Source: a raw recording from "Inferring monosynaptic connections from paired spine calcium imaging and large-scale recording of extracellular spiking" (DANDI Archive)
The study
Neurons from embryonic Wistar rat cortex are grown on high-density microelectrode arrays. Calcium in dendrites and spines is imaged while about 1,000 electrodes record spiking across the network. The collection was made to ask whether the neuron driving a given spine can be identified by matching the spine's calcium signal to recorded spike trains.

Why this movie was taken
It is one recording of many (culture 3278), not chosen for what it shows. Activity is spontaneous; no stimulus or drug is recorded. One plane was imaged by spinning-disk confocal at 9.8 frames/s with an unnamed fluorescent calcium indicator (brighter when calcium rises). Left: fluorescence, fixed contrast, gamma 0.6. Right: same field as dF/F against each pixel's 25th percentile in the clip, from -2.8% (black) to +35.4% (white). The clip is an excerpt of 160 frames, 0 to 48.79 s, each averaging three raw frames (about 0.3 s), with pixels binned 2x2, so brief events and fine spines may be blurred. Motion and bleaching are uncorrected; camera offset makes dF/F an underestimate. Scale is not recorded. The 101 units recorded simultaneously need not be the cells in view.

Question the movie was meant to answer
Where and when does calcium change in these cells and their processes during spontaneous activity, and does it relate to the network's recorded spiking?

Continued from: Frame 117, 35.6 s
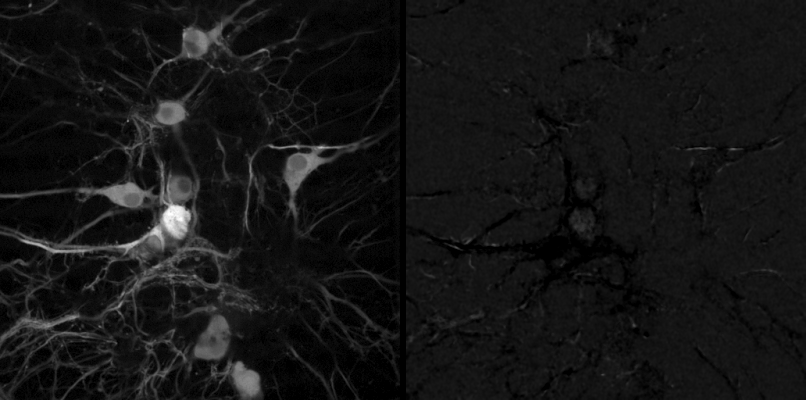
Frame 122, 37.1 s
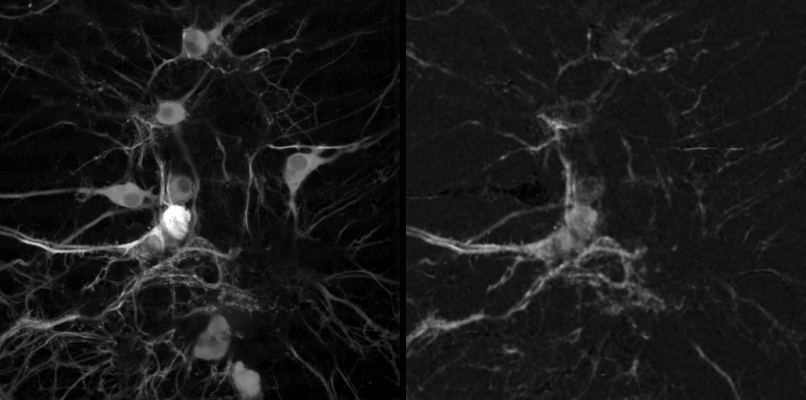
The central neurons fire a modest bout, largely clear its calcium, then join a stronger one, so the burst train resumes. From 35.9 to 36.2 s the bright soma, its neighbour, the left and ascending dendrites and the looping neurite climb in steps. Dendrites then empty by 36.5 s while the bright soma keeps an even residue that fades by 36.8 s, as expected if somata clear last. By 37.1 s the cluster dendrites are well above their 36.2 s level, probably through recurrent excitation. The array recorded firing peaks at 35.9 and 37.1 s, the second about twice as large, matching the order of strength in the calcium.

The soma above and its oblique dendrite stay weak in the first bout. In the second, that dendrite lights and the soma gains a faint ring, suggesting its spiking cell was recruited only then. The left-hand soma and its long process instead sink about 1% below their floor and remain near there at 37.1 s. The other weakly active somata decline slowly as well, so bleaching may account for this, and it is no evidence of inhibition.

The troughs at 36.5 and 36.8 s come without any jump in the position of quiet cells, so they probably reflect calcium clearance between bouts.

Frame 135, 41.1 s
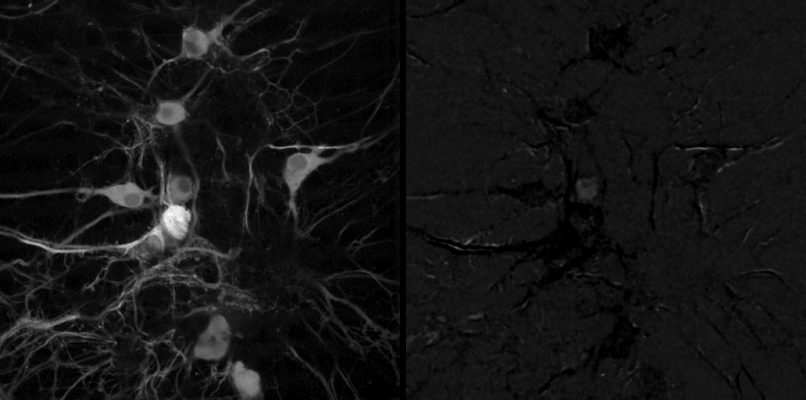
The central neurons fire two more bursts in quick succession, then clear their calcium at cell-specific rates and enter a lull. The 37.1 s bout has mostly faded from dendrites by 37.7 s, leaving an even residue in the bright soma. By 38.4 s the bright soma, its neighbour, their dendrites, the looping neurite and lower-right neurites are all high, the left dendrite at about 25%, probably through synchronous recurrent drive; the array peaks at 223 spikes per 0.25 s at 38.2 s. A second rise follows at 39.3 s, again with a network firing peak, and reaches about two-thirds of that level in the dendrites.

The soma above joins both with a rim around a darker nucleus, and its oblique dendrite lights too. It is slightly stronger at 39.3 than at 38.4 s, although the cluster is weaker, so its drive differs. It stays raised at 40.5 s while the left and ascending dendrites are nearly empty. By 41.1 s only this soma clearly keeps a residue, which its stronger second response or slower clearance could explain.

The bright soma and cluster dendrites fall below their floor by 41.1 s, and quiet cells show no jump then, so firing has probably paused. The top, upper-central, lower and left-hand somata are also 1 to 3% below floor, but they have been sinking slowly, so bleaching probably contributes.

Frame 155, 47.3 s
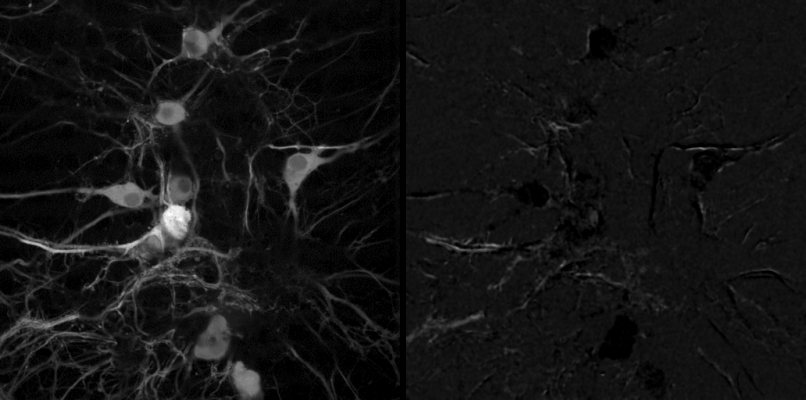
The lull breaks into a series of weak bouts, mostly shared by the two neighbouring central neurons. At 41.4 to 41.7 s the bright soma, the soma above, the oblique dendrite and the cluster dendrites rise together, with a network firing peak at 41.5 s. By 42.0 s the cluster is back below its floor while the soma above keeps about 3%, so its lasting signal probably reflects slower clearance rather than separate spiking. Further small bouts come near 42.3, 43.9 and 44.5 s, the last two close to network firing peaks, with lows between them. At 44.2 s the bright soma briefly keeps an even residue after its dendrites have emptied.

The cells differ more in strength than in timing. Near 43.9 s the bright soma leads and the soma above gains little. At 46.3 s the bright soma, its neighbour, the left and ascending dendrites and the looping neurite rise together, but the soma above does not, so shared drive is selective. This bout is mostly cleared by 46.9 s.

A thick lower-left process rises and falls with these bouts but stays above its floor in the troughs; it may belong to another neuron or have a raised baseline by now. The top, lower and left-hand somata remain mostly 1 to 5% below floor, which slow bleaching would explain.

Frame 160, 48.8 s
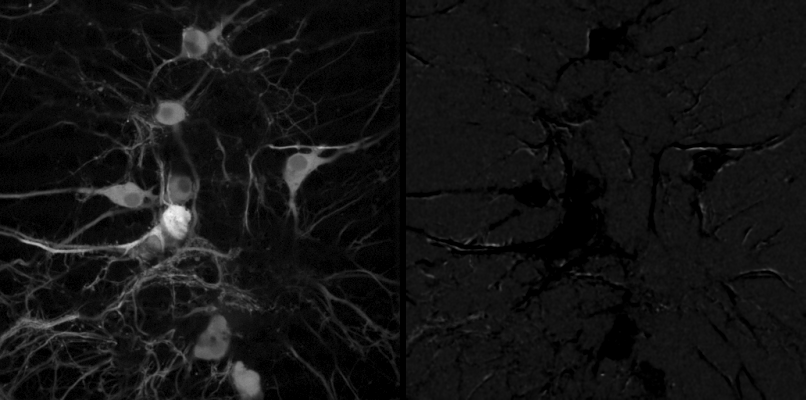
The central neurons keep only weak activity after their last bout, then drop below their usual floor as the clip ends in a lull. Through 47.9 s the bright soma stays close to its floor, while the looping neurite and processes below and to its right brighten a little, perhaps from sparse spiking or passing axons. By 48.2 s the bright soma, its neighbour and their proximal dendrites are dark across their width, and they stay so at 48.8 s. The bright soma settles about 7% below its floor, close to the lows it reached in the earlier quiet phase near 15 s, so removal of residual calcium without new firing can explain most of the fall. Quiet cells do not jump at this step, and they dim much less. The soma above also darkens less at first.

Bleaching may lower these late values: the top, lower and left-hand somata, which change little between bouts, have lost several percent since the clip began.

The thick lower-left process stays raised to 47.9 s, then largely fades with the cluster, so it probably shares the same drive. The array lists no major network firing peak after 45.5 s, which fits the lull.

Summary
Cortical neurons in this culture excite one another. Spikes admit calcium through voltage-gated channels; pumps and stores then clear it, usually from thin processes before somata. The central cluster, comprising the bright soma, its neighbour and their dendrites, was active intermittently until about 24 s, with a quiet phase from about 8 to 13 s. An irregular burst train followed until about 40 s, with strong bouts near 25.2, 27.3, 30.1, 31.9 and 38.4 s. Recurrent excitation probably synchronised these. The top soma joined the train slowly, while the left-hand and right-hand somata barely did. At 32.2 s the somata kept calcium that fine processes had largely lost. Weaker bouts ended in a final low at 48.8 s. Quiet somata lost several percent over the clip, so bleaching probably contributes to late values. Quiet cells drift slowly but do not jump at the sharp drops, so I read most of those as calcium clearance.

Two dendrites run side by side: one descends from the upper-central soma and is raised at 0.0 s; the other ascends from the cluster, branches beside that soma and is raised at 27.3 s.

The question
The movie answers this partly. Calcium changes mainly in the central cluster, its left and ascending dendrites, the looping neurite and the lower processes, most clearly at 30.1 s; the low at 11.0 s shows the contrast. The soma above the bright one follows a partly separate course, while the left-hand and right-hand somata change little.

At population level calcium does follow recorded spiking. Around the 33 listed network firing peaks the left dendrite rises by 12% on average, against 6% when the peak times are shifted, and none of 500 shifts did as well. Larger peaks bring larger rises (r = 0.70), and the steepest rises come about 0.1 s after the peak. Some bouts, as at 17.2, 34.4 and 46.3 s, have no listed peak. Which unit drives which cell or spine stays unanswered: only pooled counts are given, the units need not be these cells, single-spine signals are not securely resolved, and frame averaging hides firing order.

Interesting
First, touching neighbours fire partly out of step: the soma above led at 15.3 s without the bright soma, which led at 13.8 and 18.4 s, and the cell beside it brightened by itself at 11.4 s. They may receive different inputs or differ in excitability. I am fairly confident they differ, but not why. Paired patch recording, with and without glutamate blockers, would test this.

Second, the very bright, mottled soma is among the most responsive. It may be a strongly loaded healthy cell, or one with high resting calcium. I cannot tell; ratiometric or lifetime calcium imaging plus a viability dye could.

Third, a beaded neurite lit at 22.4 s, and weakly at 35.0 s, without a matching rise in the soma above it, and puncta lit along the right-hand neuron's descending dendrite at 4.6 and 32.8 to 33.4 s, with network activity. They could be passing axons with active boutons, or spines receiving input. Confidence is moderate for the neurite and low for the puncta. Faster motion-corrected imaging, axonal and synaptic markers, and NMDA-receptor block would help separate these.

